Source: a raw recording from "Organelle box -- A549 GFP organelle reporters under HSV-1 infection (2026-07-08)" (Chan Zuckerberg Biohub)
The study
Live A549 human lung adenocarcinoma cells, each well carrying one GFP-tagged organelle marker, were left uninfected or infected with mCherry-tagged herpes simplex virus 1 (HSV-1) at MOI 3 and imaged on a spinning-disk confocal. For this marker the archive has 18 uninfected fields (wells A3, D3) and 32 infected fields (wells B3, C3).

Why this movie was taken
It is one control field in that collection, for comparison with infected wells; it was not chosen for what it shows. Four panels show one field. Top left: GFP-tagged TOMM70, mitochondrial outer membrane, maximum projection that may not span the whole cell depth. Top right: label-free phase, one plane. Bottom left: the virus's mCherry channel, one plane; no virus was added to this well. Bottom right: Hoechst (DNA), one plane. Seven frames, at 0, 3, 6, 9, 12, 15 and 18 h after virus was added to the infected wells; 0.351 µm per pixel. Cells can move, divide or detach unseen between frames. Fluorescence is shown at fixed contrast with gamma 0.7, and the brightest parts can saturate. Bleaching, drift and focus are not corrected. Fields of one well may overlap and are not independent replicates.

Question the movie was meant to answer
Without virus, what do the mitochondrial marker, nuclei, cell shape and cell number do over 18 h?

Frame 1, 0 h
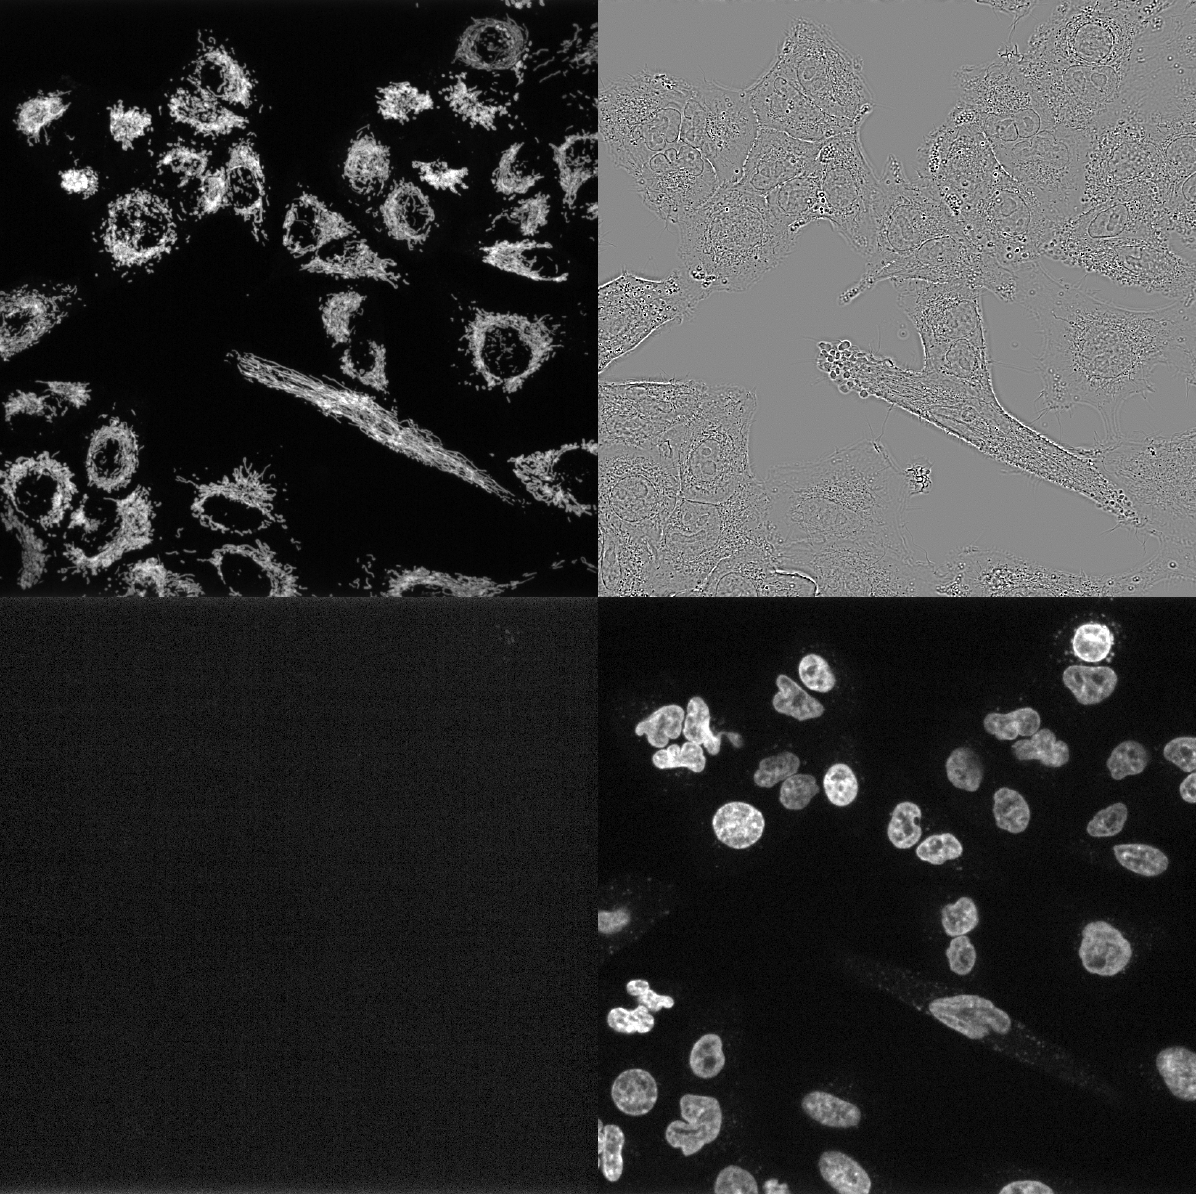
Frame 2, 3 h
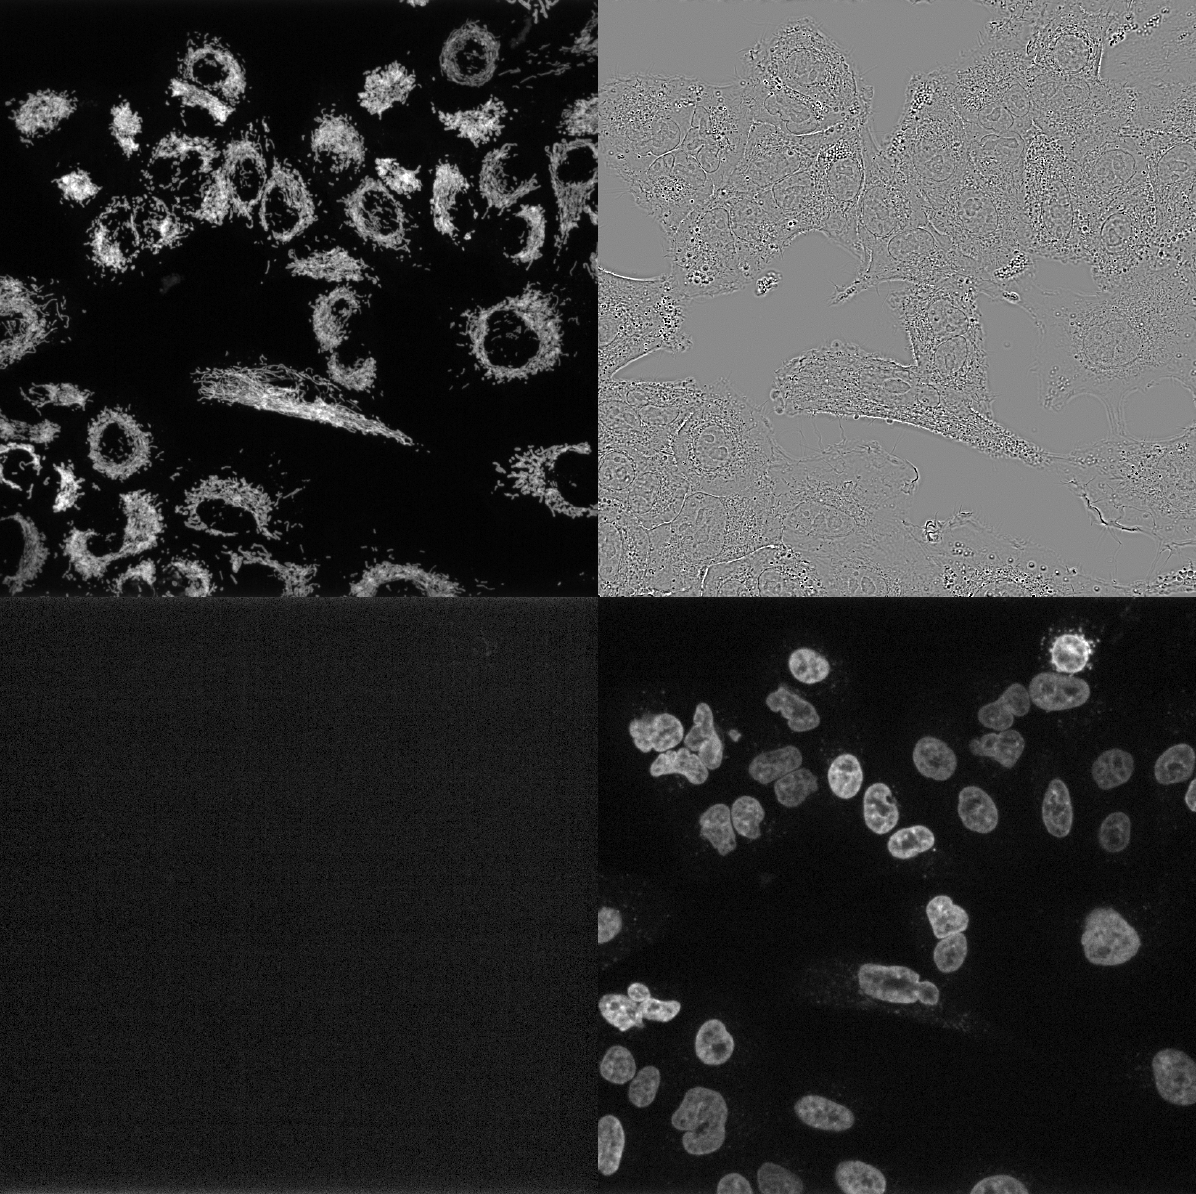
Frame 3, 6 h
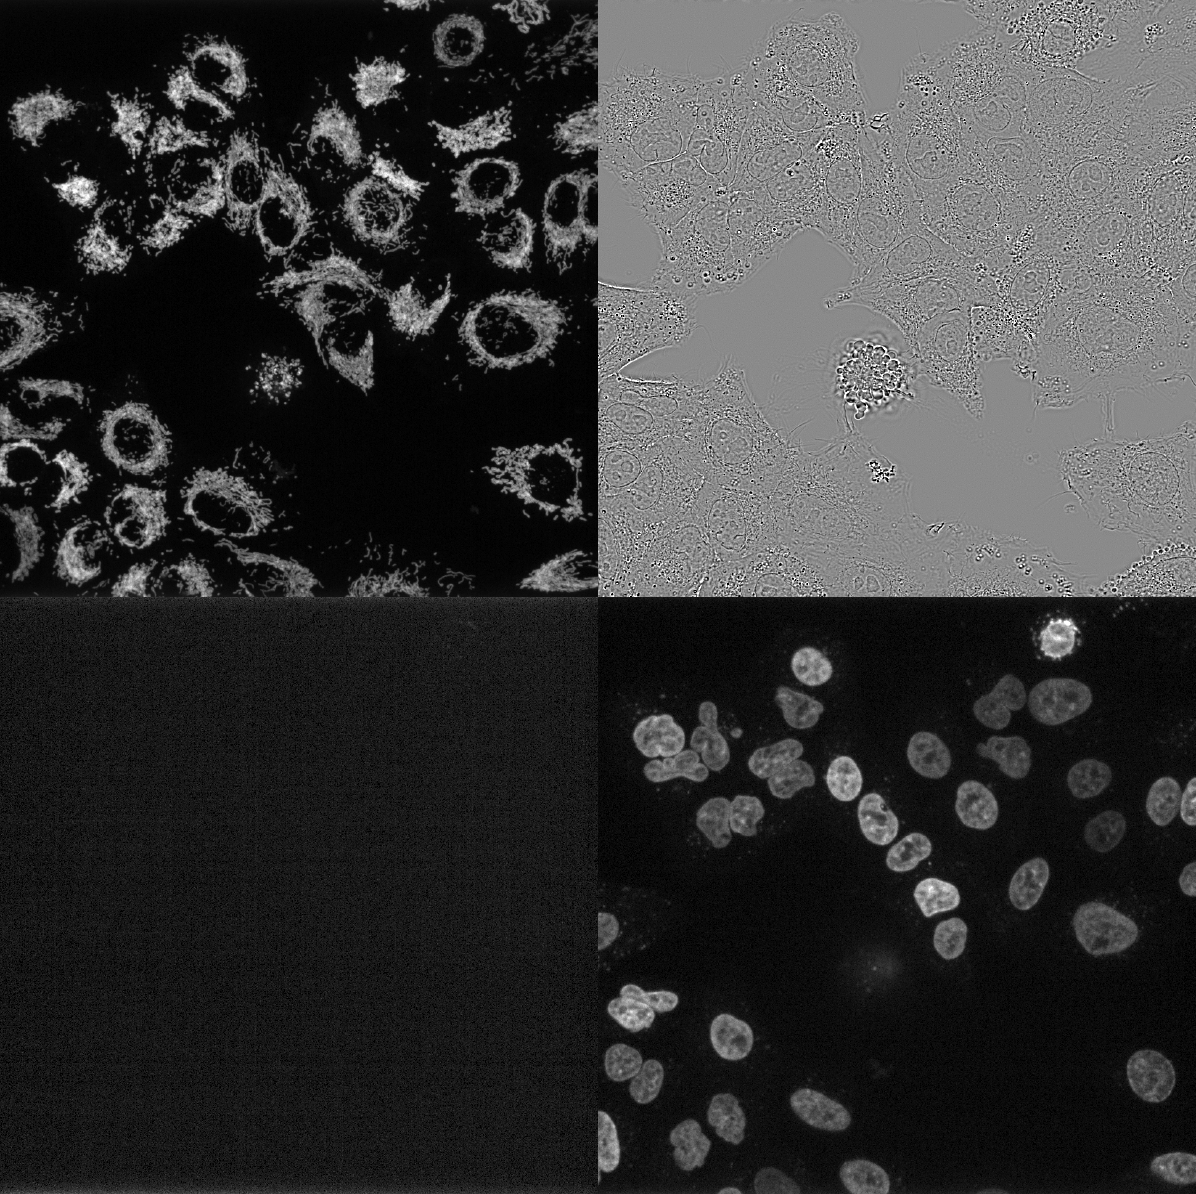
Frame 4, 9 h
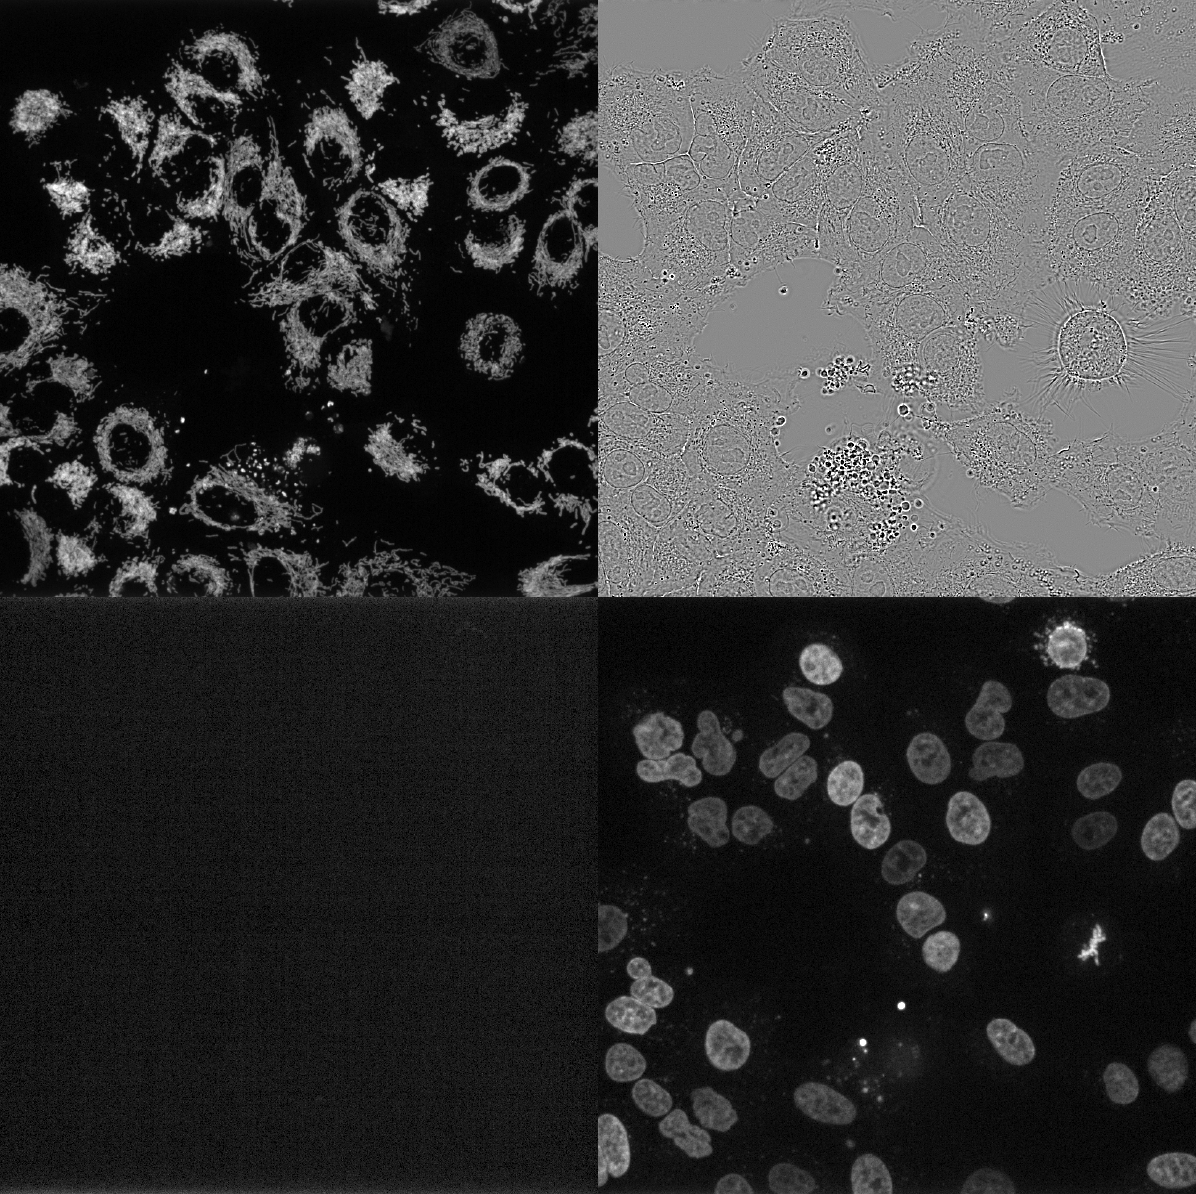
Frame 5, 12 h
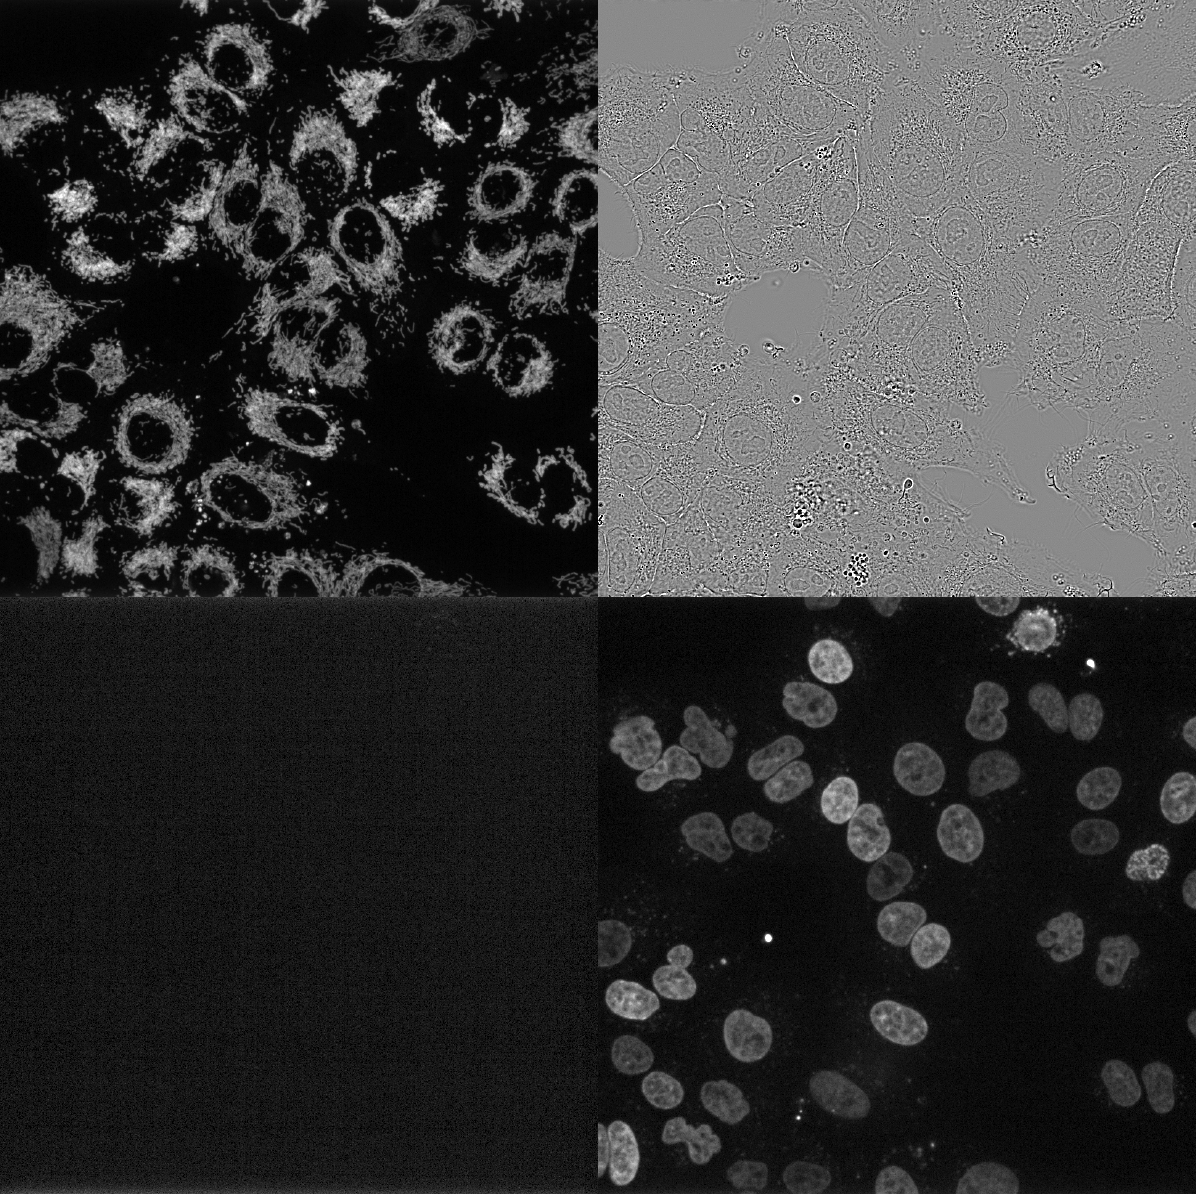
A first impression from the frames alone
A non-dividing cell keeps a halo of Hoechst-channel puncta for 18 h, with dim, hazy TOMM70 and co-moving specks in the virus channel. Seen: Hoechst-channel puncta surround one bright nucleus in all seven frames, and no neighbour shows a comparable halo. The nucleus shows no visible division, and faint virus-channel specks beside it move with it although no virus was added. The same cell appears to have a broad, dimmer and hazier TOMM70 ring than its neighbours, clearest from 12 h. Established: lipofuscin fluoresces across a wide spectrum and gathers in lysosomes of stressed or senescent cells; Hoechst can also collect in acidic compartments or label cytoplasmic DNA, including mycoplasma or released mitochondrial DNA. Inference: signal in two channels favours broad autofluorescence in a senescent-like cell. The weak TOMM70 could mean low transgene expression, thin spreading or mitochondrial turnover. The puncta are certain; their identity is not. Such cells could also be mistaken for weak virus signal in infected wells.

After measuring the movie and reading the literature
Glowing granule ring does not prove senescence
One uninfected lung cancer cell keeps a bright ring of small blue-channel granules for 18 hours, a few also faintly red, but weaker to equal blue rings occur around other cells, including nuclei that appear to come from recent divisions, so the ring alone does not mark a cell that has stopped dividing.

No test that could name these granules exists in the data: there is no unstained well, lysosome marker, senescence stain or mycoplasma test. What follows separates what is seen from what is inferred.

Seen: one uninfected cell near the top edge carries a ring of Hoechst-channel granules in seven of seven frames. It has the largest summed granule signal of 133-191 control nuclei in four frames, and ranks 9th, 10th and 3rd in the others. Faint virus-channel specks travel with it. Its 23 specks sit on blue granules more than rotated controls allow (p=0.0002), although a shift test failed in two of seven frames. No virus was added, and the specks do not build up.

How unusual is it? Less than the first reader thought. With higher gain, granules surround many nuclei. Other nuclei with at least twelve granules account for 121 of 1,121 cell-frames, rising from 6 of 132 at 0 h to 38 of 190 at 18 h. Part of that rise may be background, which also increased. The repeated red specks do remain unusual: other cells have at least three in only 2 of 1,121 cell-frames.

A halo does not by itself mean cell-cycle exit. In a D3 field, a nucleus of 2,111 px is replaced three hours later by two of 1,065 and 1,078 px; both show halos afterwards, with filamentous, relatively dim TOMM70. A rounded bright nucleus in another A3 field is followed by a haloed pair. These are two hand-picked cases with division inferred across gaps, and they lack the red specks, so they do not test the red-specked kind of cell.

The 'hazy' TOMM70 is a dim, crisp filamentous network. Lower marker level is the simplest inference; turnover is untested. In other cells, granule signal did not accompany low TOMM70.

Granule identity is inferred. In this cell nuclear Hoechst fell at least 3.5-fold without a steady fall in granule signal. Autofluorescence predicts this; so would dye collecting in an acidic store. Red overlap favours autofluorescence for the subset showing it, but most haloed cells have no red, so their granules may differ. Bleed-through from blue is disfavoured, because the brightest nuclei give no red excess.

The nearest paper opened describes broad-spectrum lipofuscin in cultured fibroblasts; others describe glowing lysosomes and lysosomal trapping of a basic fluorescent drug. The dataset record says nothing on this. Only the instance is new. I regard it as most likely an ordinary feature, useful as a caution for sensitive virus thresholds; an unstained well and a lysosome marker would decide.

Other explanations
Main-source estimates for the blue signal overlap with the best explanation.
1. Mostly Hoechst trapped in acidic compartments, about 35%. For: control puncta rise while nuclei dim; most haloed cells lack red. Against: the opened Hoechst paper reports low fluorescence for free and acid-protonated dye; the red subset needs another source.
2. Mostly autofluorescence, about 35%. For: two channels in register; no fall with nuclear dye. Against: most haloes lack red; lipofuscin is often too weak to see in culture.
3. Engulfed apoptotic debris, about 10%. For: debris is present. Against: halo already there at 0 h; no engulfment seen.
4. Cytoplasmic or mitochondrial DNA, about 7%. Against: no TOMM70 overlap, but GFP is a projection and Hoechst one plane, so weak.
5. Mycoplasma, about 5%. For: puncta around many cells. Against: strong cell-to-cell differences, red specks. Untested.
6. Artefact: blue halo under 3%; red specks at 12-18 h about 10%, as they lie near the bright top edge. Nuclear bleed-through is disfavoured: the brightest 5% of nuclei show no red excess (-0.35 grey, others -0.63), although a weak correlation exists (0.12); the brightest speck is about 38 grey above background.
7. Virus carry-over, under 2%: present at 0 h, no rise, no virus added.

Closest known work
Nearest, opened (passages): PMC11249248, lipofuscin in cultured fibroblasts treated with pro-senescent agents; states emission from 400 to 700 nm interfering with several channels. Same: multi-channel granules. Different: cell type, induced senescence, stain-based identification; it also says the signal is often too weak in culture. Opened, passages: PMC8973892, autofluorescent granules in CD68-positive lysosomes of microglia, only some lysosomes glowing, as only some puncta are red here; different cell, with a lysosome marker. PMC6756094, a basic fluorescent drug trapped in acidic vesicles of melanoma cells; different dye. PMC7674423, Hoechst protonation and pH-dependent fluorescence; bacteria. PMC6952905, Hoechst staining of mycoplasma; a rival. PMC11468280 and PMC10906819, long live Hoechst imaging; searched for lysosome, cytoplasm and A549, with no relevant passage returned. Not opened: PMC4931842 (abstract), blue and red autofluorescence differ in worms. What is left as new: only this instance, a seven-frame record in one A549 TOMM70-GFP cell, with its graded distribution in four control fields.

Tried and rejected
First spot score: masks swallowed the halo (rank 130 of 160 at 6 h); dropped. Second: contaminated by neighbouring edges; kept for trends only. Third: allowed shared puncta, giving 10/149 to 50/191 haloed nuclei; replaced by unique assignment, 6/132 to 38/190 excluding this cell. My first report gave the shared count and a wrong denominator for other cells (1,128; correct is 1,121). Field-overlap test: positive control 1.03, but fields from different wells scored up to 1.00, so it cannot decide; overlap remains untested and the four fields are not assumed independent. Phase match: none, planes may differ. Mistaking specks for infection: brightest speck 62 grey over background 24; infected fields reach 185-190 at the 95th percentile by 18 h; only sensitive early pixel thresholds could be affected. Processing: Hoechst and mCherry are single planes, so projection cannot create their overlap; GFP is a projection, so its overlap test and dimness are weaker. Downsizing, gamma, 8-bit saturation and focus drift can alter counts and intensity trends; the gamma was inverted for Hoechst. Three-hour sampling can hide divisions or debris uptake. Fifteen of 18 uninfected fields, this one aside 14, were not opened.

